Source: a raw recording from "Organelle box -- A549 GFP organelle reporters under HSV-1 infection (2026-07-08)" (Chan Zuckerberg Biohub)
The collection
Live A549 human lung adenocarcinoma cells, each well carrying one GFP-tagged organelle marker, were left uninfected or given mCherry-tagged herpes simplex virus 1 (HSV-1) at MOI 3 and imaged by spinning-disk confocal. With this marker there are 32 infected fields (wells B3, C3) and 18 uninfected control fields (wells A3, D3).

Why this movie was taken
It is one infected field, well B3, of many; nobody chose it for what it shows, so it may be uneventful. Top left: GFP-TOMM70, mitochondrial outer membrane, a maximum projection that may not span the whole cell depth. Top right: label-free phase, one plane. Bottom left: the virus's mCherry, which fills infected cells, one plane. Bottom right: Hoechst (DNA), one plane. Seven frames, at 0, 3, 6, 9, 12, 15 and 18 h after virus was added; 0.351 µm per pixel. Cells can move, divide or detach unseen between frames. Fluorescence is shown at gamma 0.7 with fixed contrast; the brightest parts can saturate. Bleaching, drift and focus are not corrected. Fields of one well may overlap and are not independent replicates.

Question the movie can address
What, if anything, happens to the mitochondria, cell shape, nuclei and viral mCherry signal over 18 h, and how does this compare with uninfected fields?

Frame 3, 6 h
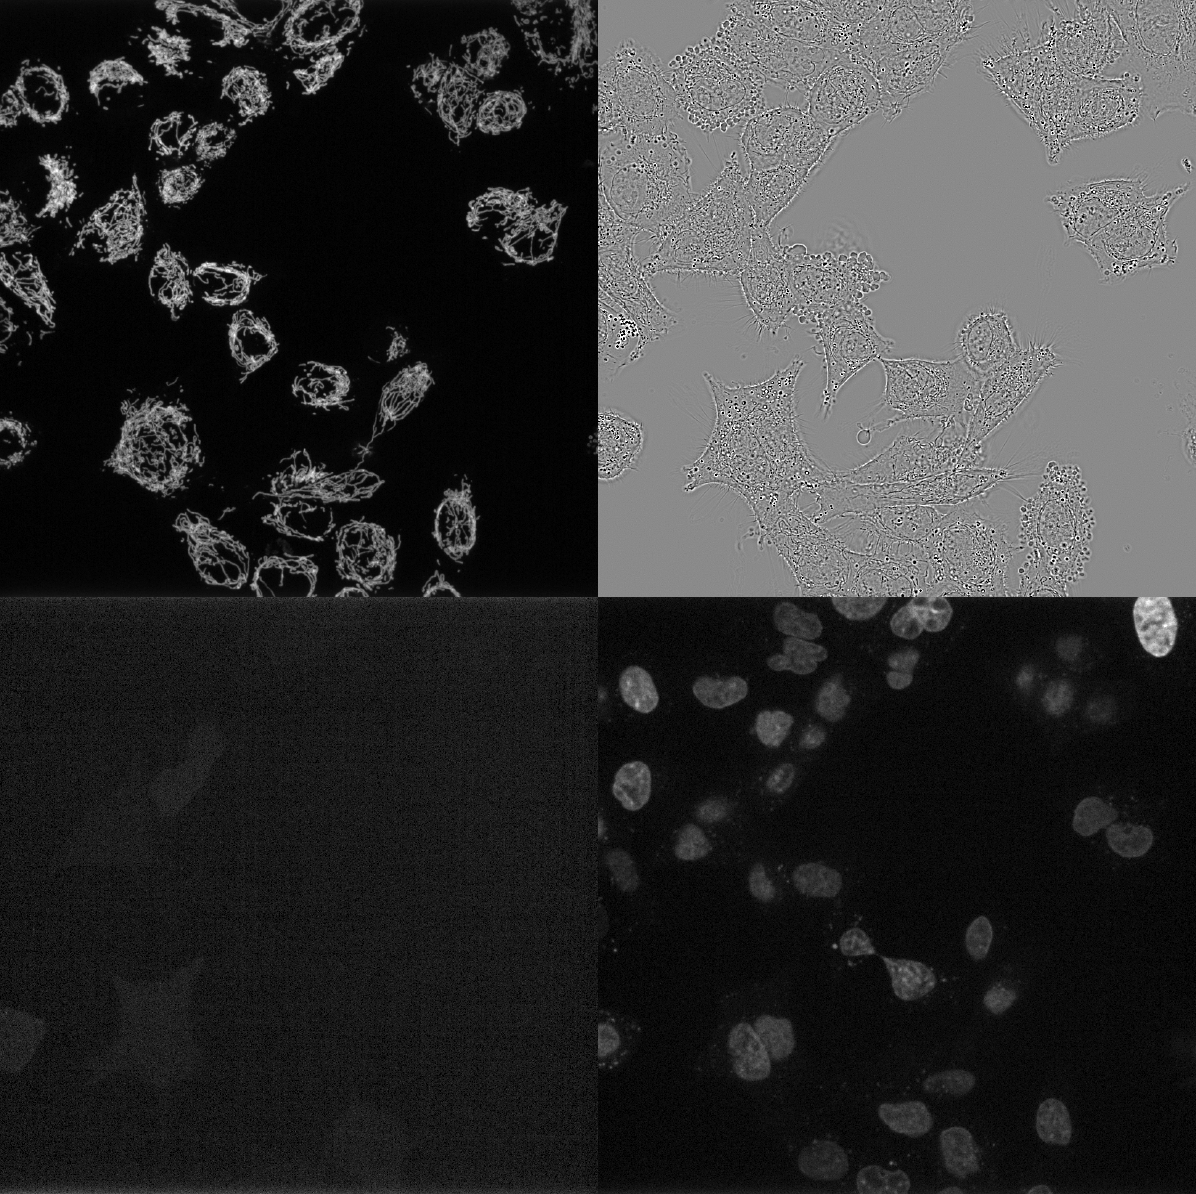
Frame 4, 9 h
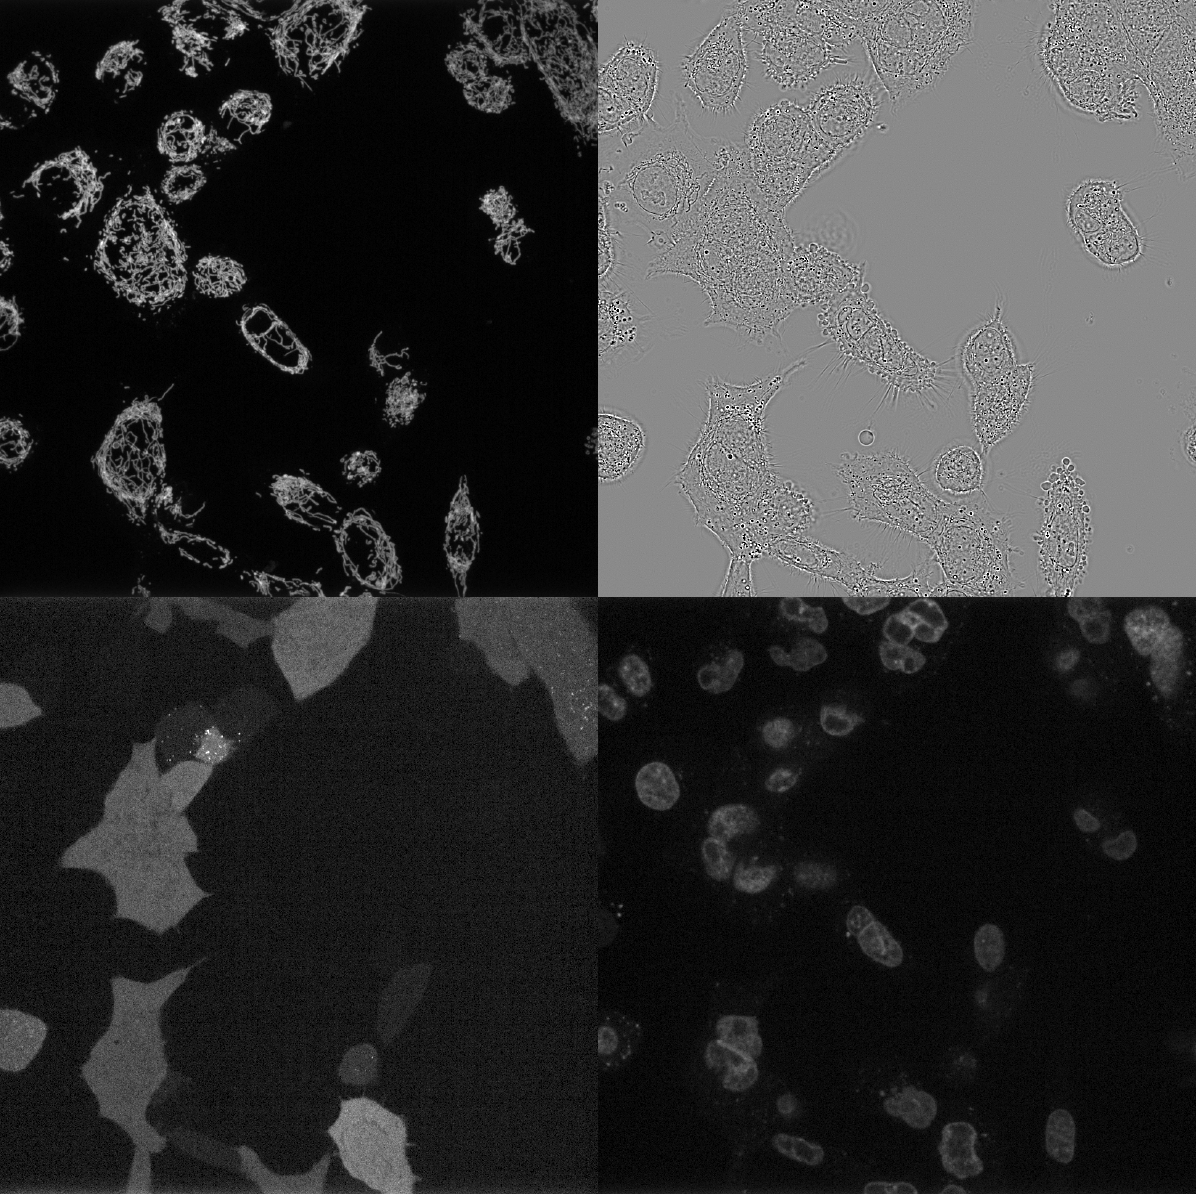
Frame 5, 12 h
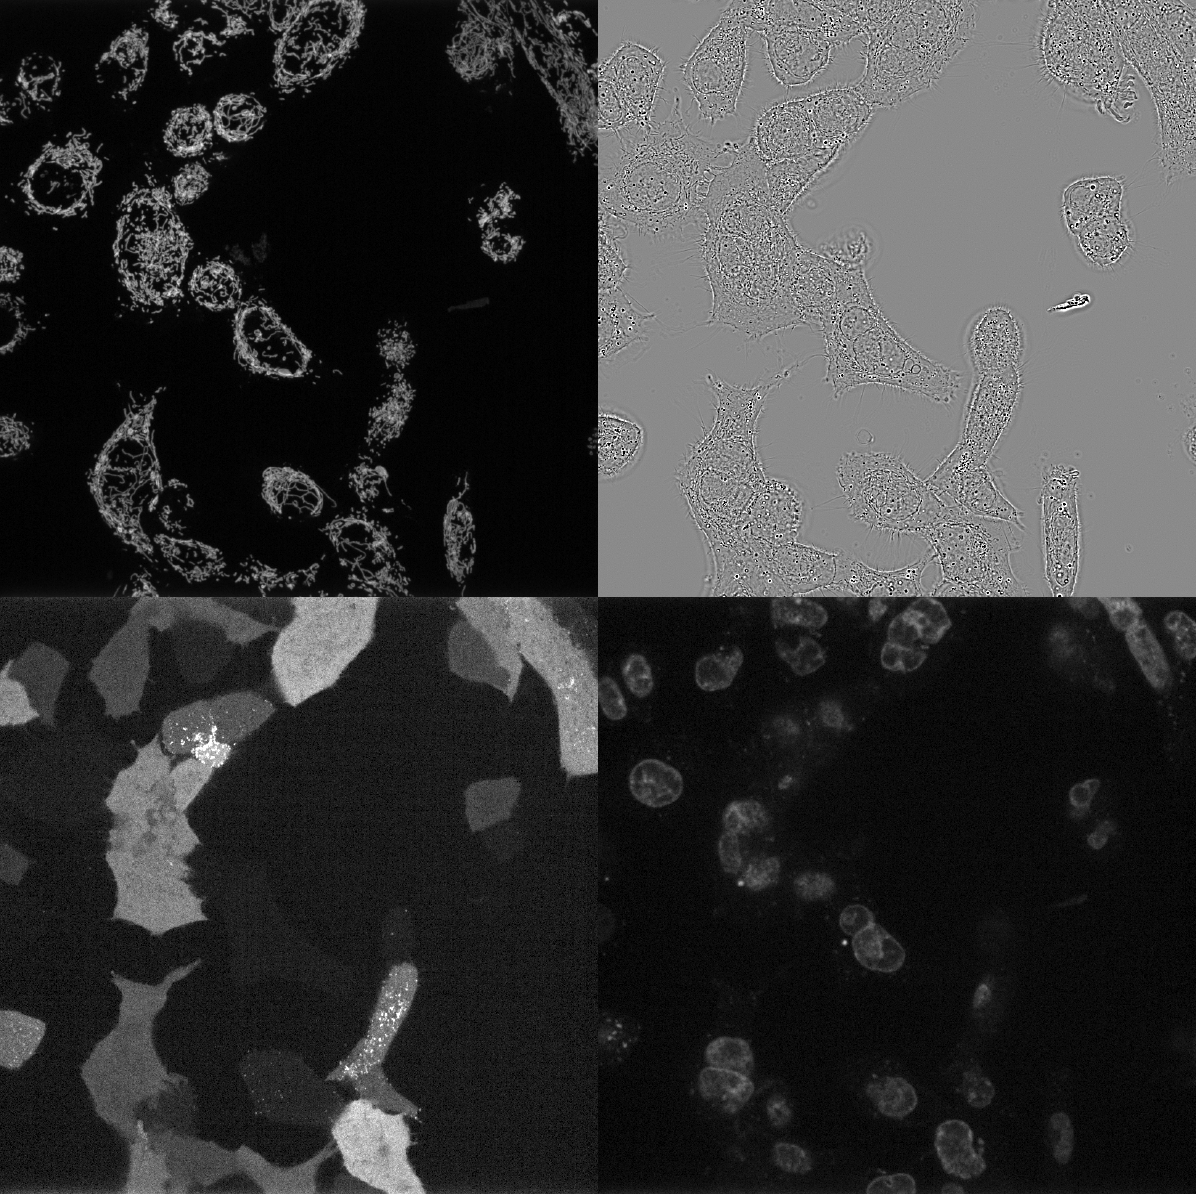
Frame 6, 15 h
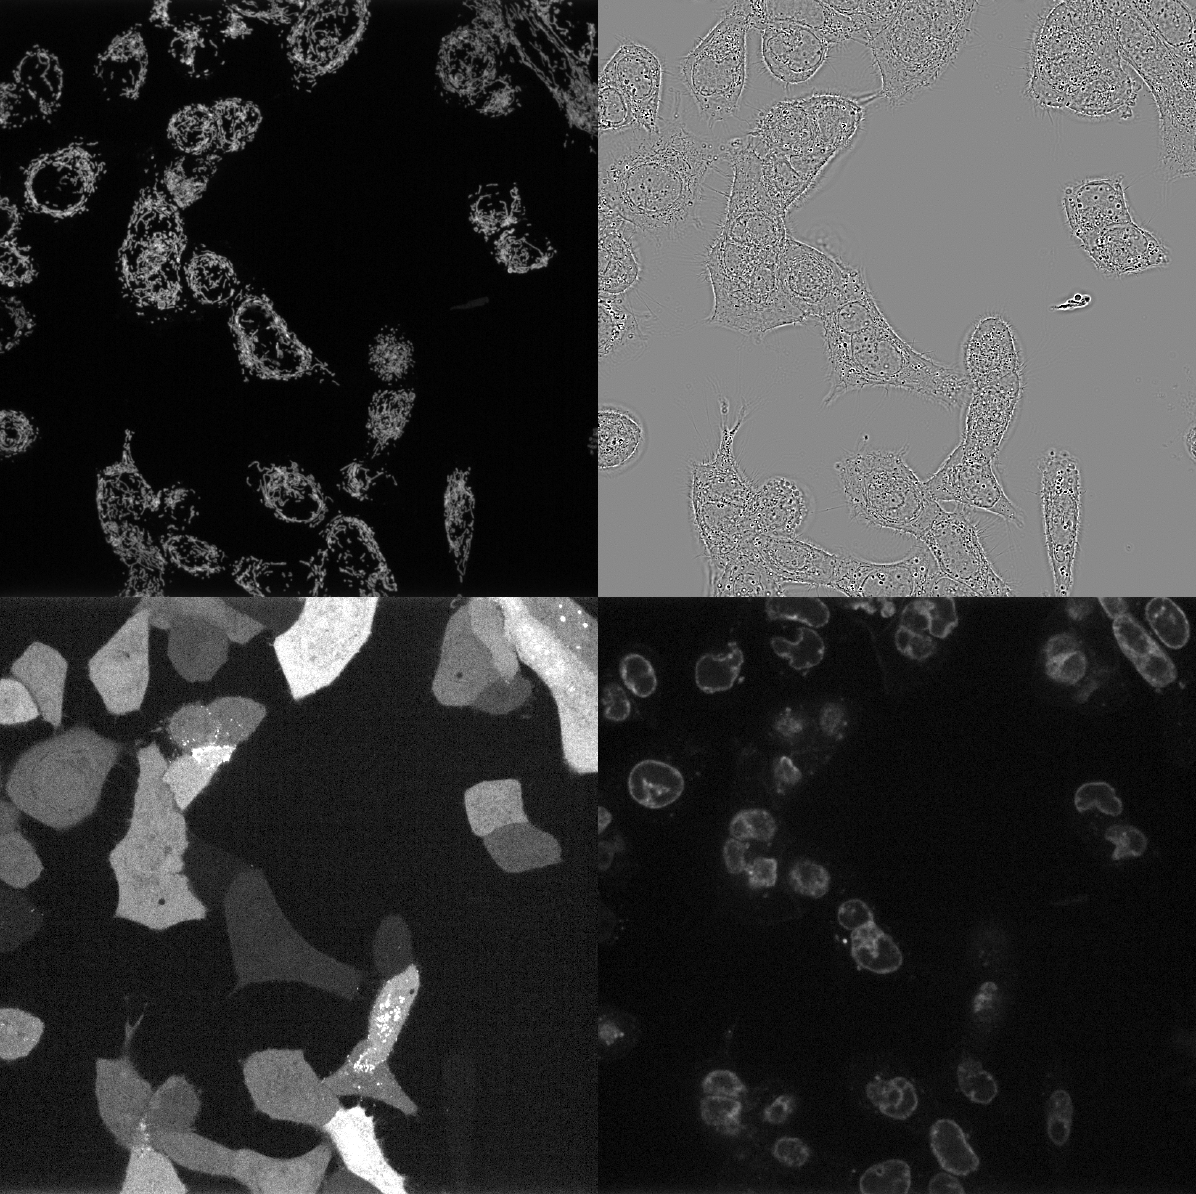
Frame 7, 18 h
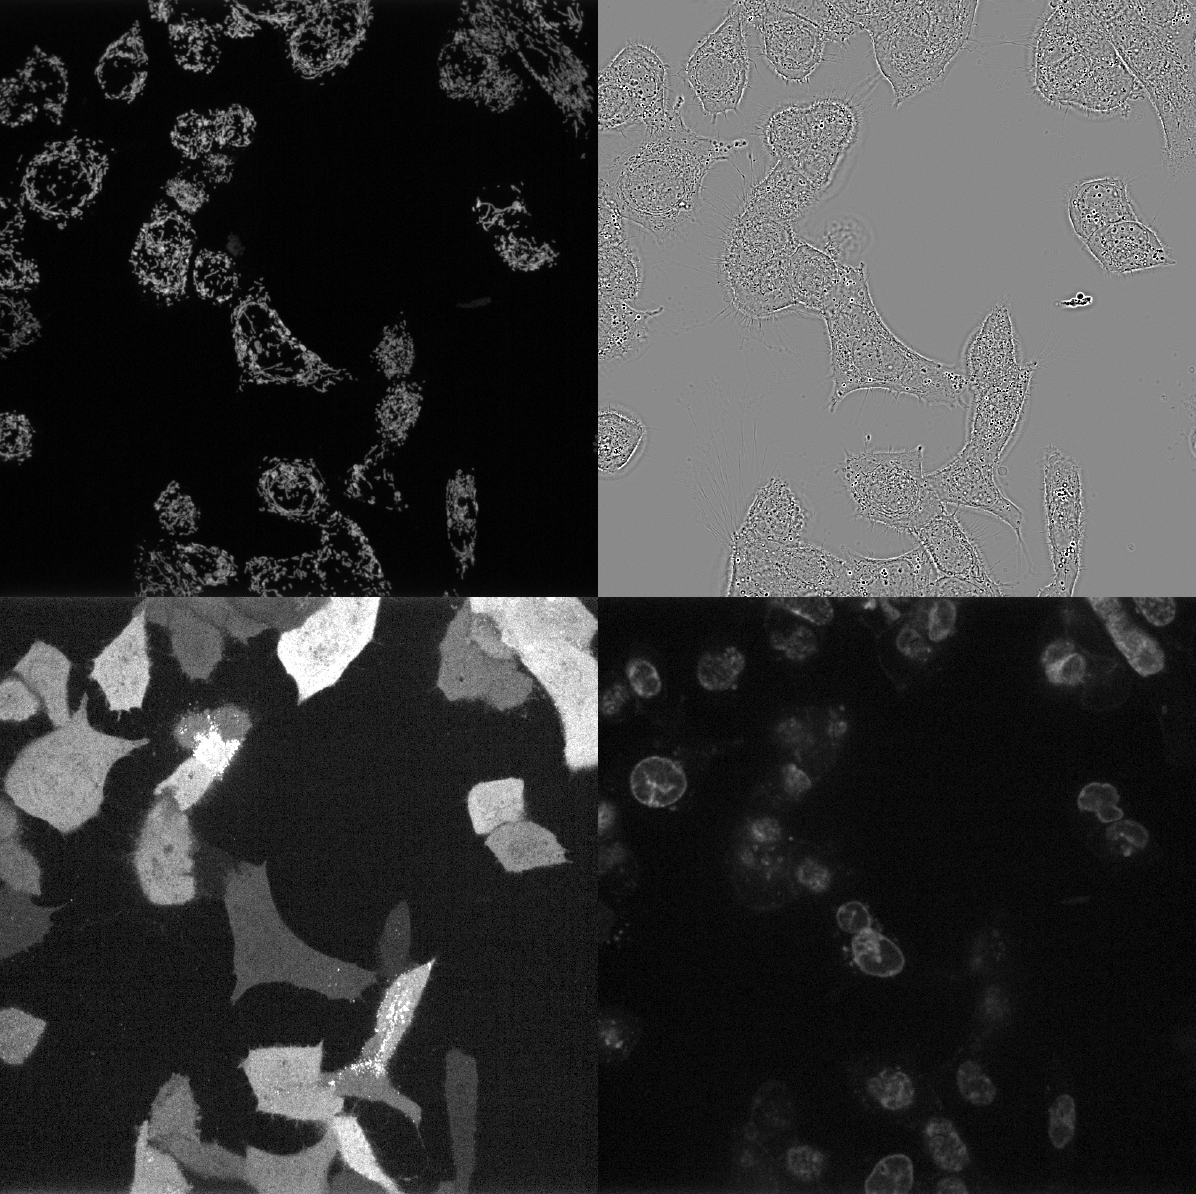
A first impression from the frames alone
Bright mCherry puncta arise at a cell-cell boundary while diffuse reporter there is still low. Seen: at 9 h bright puncta mark this place although the surrounding cell is only faintly positive. At 12 h they are dense along the junction of two cells with different reporter levels, and by 15-18 h the wedge-shaped cell is very bright and puncta still dot the dimmer neighbour. Known: mCherry survives in lysosomes. Inference: puncta preceding strong diffuse signal fit uptake of mCherry-bearing debris or fragments from a neighbour at least as well as storage of the cell's own protein. Overlap of cells in one plane is an alternative.

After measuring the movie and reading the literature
Bright viral specks beside a shrunken infected cell
At one site in one herpesvirus-infected field, bright red specks lie in the cytoplasm of a barely red cell next to a small, granular, very red neighbour, but whether they came from that neighbour is untested, and one infected cell elsewhere made such specks with no red neighbour.

No test of transfer could be run: the data have one mCherry plane, no membrane, donor or lysosome label, and 3 h between frames. The one spatial test available, distance to the suspected donor, came out against it.

The specks themselves are real. At 9 h a barely mCherry-positive cell (+37 on a 1000 scale) holds 7 bright puncta beside a small granular wedge that is already bright (+275); at 12 h it holds 9, and a string runs up the junction. The detector finds 1-4 spots per field before 9 h here and 0-3 in two uninfected movies, against 54-164 later. But puncta in the dim cell are no closer to the wedge than chance at 9, 12 or 15 h (p=0.75, 0.14, 0.27), so they are not really a boundary feature. Nor do they demonstrably precede the cell's own reporter: at 6 h both dim cells are at background, and at 9 h both signals are present.

The wedge seems to be one of two small cells formed from a rounded cell after 0 h. Both are weakly positive at 6 h. By 9 h the lower one is smooth with a nucleus; the upper is granular, with no in-plane nucleus and few mitochondria. That it is dying is inference; depth could also hide its nucleus.

One cell in field_C_3_11 speaks against the first reader's logic. At 6 h, 15 of 17 of its puncta lie in a nucleus with Hoechst-poor regions, with diffuse signal near background and no positive cell nearby. The count uses a hand-drawn nucleus; a faulty automatic mask gave 4 of 17. Bright puncta with little diffuse signal can thus arise without a donor. Nuclear foci elsewhere are weaker evidence, and a punctate cell in the main movie is mostly cytoplasmic.

At the target site the puncta look cytoplasmic (1 of 15 nuclear at 9 h, p=0.13, not significant). Wedge material, overlapping or taken up, is about 45% together, uptake alone about 23%, the cell's own assemblies about 33%. A neighbour-clustering test was positive at 12 h but rests on faulty segmentation and is set aside.

The record mentions no puncta and has no paper. The nearest known results are nuclear aggregates of tagged VP26 in HSV-1, engulfment of infected epithelial neighbours and trogocytosis in influenza-infected A549 cultures. What remains new is one untested site. A z-stack with a membrane label and a mixed-label culture would decide it.

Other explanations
1. The dim cell's own viral or reporter assemblies, about 33%. For: puncta occur in all 4 infected movies; one clear donor-free case; diffuse and puncta appear together. Against: no nuclear-first phase seen here, but 3 h sampling could hide it and 1/15 vs 22% is not significant.
2. Overlap in one plane (wedge lobes over or under the neighbour), about 22%, counted in the leading account. For: junctional string continuous with the wedge, ragged edge. Against: isolated spots at the far side.
3. The cell's own mCherry stored in lysosomes, about 14%. For: mRFP/mCherry fluorescence persists in lysosomes. Against: bright puncta at only +37 diffuse; no enrichment on phase granules at 9 or 12 h (percentiles 0.70, 0.14), though at 15 h 5 puncta sat at percentile 0.91.
4. Virions or capsids at a junction or surface, about 6%. For: edge puncta. Against: spot brightness; construct unstated.
5. Noise, autofluorescence or bleed-through, under 2%: absent at 0-6 h and in uninfected fields; GFP at puncta percentile 0.84, 0.55, 0.28 and Hoechst 0.66, 0.60, 0.04 at 9, 12, 15 h, so no consistent overlap.
Image processing: mCherry is one plane, not a projection, so projection cannot make these puncta, but one plane cannot separate overlap from inside. Downsizing blurs close spots, gamma 0.7 lifts dim signal (undone for measurement), clipping hides puncta in bright cells. GFP is a possibly incomplete maximum projection and Hoechst one plane, so 'few mitochondria' and 'no nucleus' could partly be depth effects.

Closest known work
Nearest: PMC3432071 (opened at passages): tagged VP26 in HSV-1 forms nuclear aggregates depending on tag, cell type and stage. Same: fluorescent nuclear foci in infected cells. Differs: the tag here is unknown, most cells are diffuse, transfer not addressed. 
Nearest for uptake: PMC10837083 (opened at passages): epithelial cells engulf Salmonella-infected neighbours; different pathogen. PMC8074074 (opened at passages): trogocytosis in influenza-infected MDCK and A549 co-cultures; different virus, membrane dye and nucleoprotein.
Others opened at passages: PMC5671993, mCherry HSV-1 onset varies by more than 3 h; PMC7948757, gC-mCherry juxtanuclear then spread in compartments; PMC3312246, phagocytosis-like herpesvirus entry; PMC3931630, mCherry in lysosomes.
Left as new: only one untested site in which HSV-1 reporter puncta lie in a dim A549 cell beside a granular wedge. The search was limited to 10 queries of open papers.

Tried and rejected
- First puncta script returned nothing; replaced by a check.
- Distance to wedge: no significant clustering in the left cell at 9, 12 or 15 h.
- Puncta versus GFP, Hoechst and phase: no consistent enrichment.
- Automatic neighbour test: 9 h 2 vs 1.2 expected (p=0.31); 12 h 14 vs 4.5 expected (0 of 2000 shuffles), which on its face favours spread between neighbours. Not relied on: cells are split into several regions and puncta are assigned to merged or adjacent regions.
- Automatic nucleus mask in field_C_3_11 at 6 h gave 4 of 17 puncta inside; it was too small (70 µm²; 152 µm² at 3 h). Overlay prompted the hand ellipse giving 15 of 17, so that count is not blind.
- Puncta outside mCherry-positive cells: few and uninformative for transfer.

